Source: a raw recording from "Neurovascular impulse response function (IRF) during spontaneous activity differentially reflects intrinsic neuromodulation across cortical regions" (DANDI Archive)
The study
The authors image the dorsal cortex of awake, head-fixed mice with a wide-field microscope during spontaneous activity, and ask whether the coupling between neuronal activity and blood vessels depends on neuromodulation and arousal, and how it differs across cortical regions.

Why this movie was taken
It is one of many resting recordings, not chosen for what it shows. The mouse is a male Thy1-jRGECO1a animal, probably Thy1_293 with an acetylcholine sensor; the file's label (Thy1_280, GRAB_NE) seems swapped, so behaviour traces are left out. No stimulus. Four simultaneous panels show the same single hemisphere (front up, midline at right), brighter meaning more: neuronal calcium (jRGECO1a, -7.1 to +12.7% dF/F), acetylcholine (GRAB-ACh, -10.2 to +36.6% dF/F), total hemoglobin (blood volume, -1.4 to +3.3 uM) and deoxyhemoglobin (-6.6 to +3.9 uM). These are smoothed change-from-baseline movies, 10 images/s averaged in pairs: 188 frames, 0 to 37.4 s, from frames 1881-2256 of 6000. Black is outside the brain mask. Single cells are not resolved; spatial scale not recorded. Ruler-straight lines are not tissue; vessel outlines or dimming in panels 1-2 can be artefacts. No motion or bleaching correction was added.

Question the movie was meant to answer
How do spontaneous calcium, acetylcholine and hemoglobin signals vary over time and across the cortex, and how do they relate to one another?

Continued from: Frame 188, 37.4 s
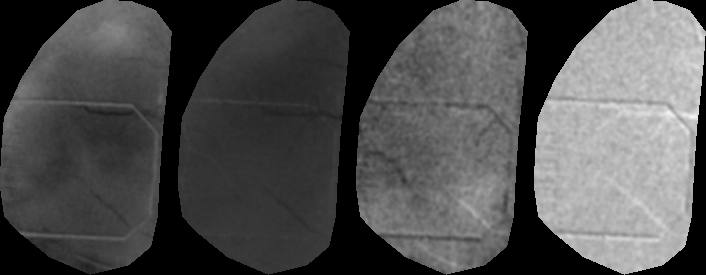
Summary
In this resting cortex, regional bursts of excitatory neurons are followed about a second later by regional arterial filling, while acetylcholine, probably tracking arousal, rises and falls more slowly over the whole hemisphere. The hemisphere began in a low-cholinergic state (0 s), with a brief, widespread calcium burst at 0.4 s and then shifting regional patches. Acetylcholine rose to about 8 s through bursts at 5.8 and 7.0 s and fell until 11.6 s.

A widespread burst at 13.0 s, led by visual cortex from 12.0 s, opened an active bout of about ten seconds. Activity peaked at 15.6-16.2, 19.2 and 20.8 s, mainly in medial, central and adjoining frontal cortex. Pial arteries dilated at 14-15, 16, 18.8-19.8 and 21.8 s, interrupted by falls in volume.

From about 22.4 s acetylcholine waned everywhere. Short bursts at 27.4 s (medial) and 32.0-32.4 s (medial, then visual) still produced clear hyperemia at 28.0 and 33.0 s. Neurons then fell into a lull that spread from frontal to central and finally posterior cortex (34-36 s), and frontal and central arteries emptied. A rebound at 36.2-36.4 s was brief.

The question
The movie answers it partly. Calcium varies fastest, in regional patches. Acetylcholine varies over many seconds with some faster steps, broadly, and trails calcium by about 1.2 s at its best match (r 0.86). Blood volume has a regional and a shared part. With the hemisphere average removed, calcium leads blood volume by about 1 s (mean r 0.61; at most 0.20 when the traces are shifted out of register), and another recording from this mouse gives the same lag. The shared swings show no such order. Fast deoxyhemoglobin changes run opposite to blood volume, about 0.4 s later (r about -0.8), but its slow level does not: it stayed high after 29 s with blood volume above baseline.

Coupling is therefore incomplete: volume fell with acetylcholine high (17.4 s), rose uniformly without a preceding burst as acetylcholine fell (24.4 s), and filled strongly at modest acetylcholine (28.0 s). Lateral cortex filled less in the active bout, but in proportion to its weaker calcium. One short excerpt, without behaviour or noradrenaline, cannot show what arousal or acetylcholine causes; motion and hemoglobin absorption also limit the comparison.

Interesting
1. Acetylcholine rose about 2.7 times as high in anterior frontal as in far posterior cortex (22.2 s), yet about half of each region's fall was complete by 25 s. The same gradient appears in another recording from this mouse. This could mean denser cholinergic input or stronger sensor expression; the shared decay argues against slower frontal clearance. The pattern is clear, its cause uncertain. Test with a ligand-insensitive sensor, hemoglobin correction and imaging of cholinergic axons.

2. Dilation reached beyond the active tissue: at 28.0 s anterior and lateral cortex gained at least 1.6 uM with little firing, against about 2 uM medially. This could be dilation conducted through arterial endothelium, which spreads over more than 1 mm in mice (PMC12337775), or a global, arousal-linked component (PMC4922613). I am fairly sure of the spread, less of the mechanism. Test by measuring diameters with two-photon imaging during focal optogenetic activation, with and without endothelial gap junctions, while recording pupil size.

3. A calcium lull moved from frontal (34.0 s) to medial central (34.2 s), lateral (34.6-35.0 s) and posterior cortex (36.0 s), and blood volume fell in frontal and central tissue from 35.2 s. Withdrawn activity may permit constriction. The lull is clear, the causal link tentative. Test with simultaneous electrophysiology to identify down states, and by briefly silencing frontal neurons.

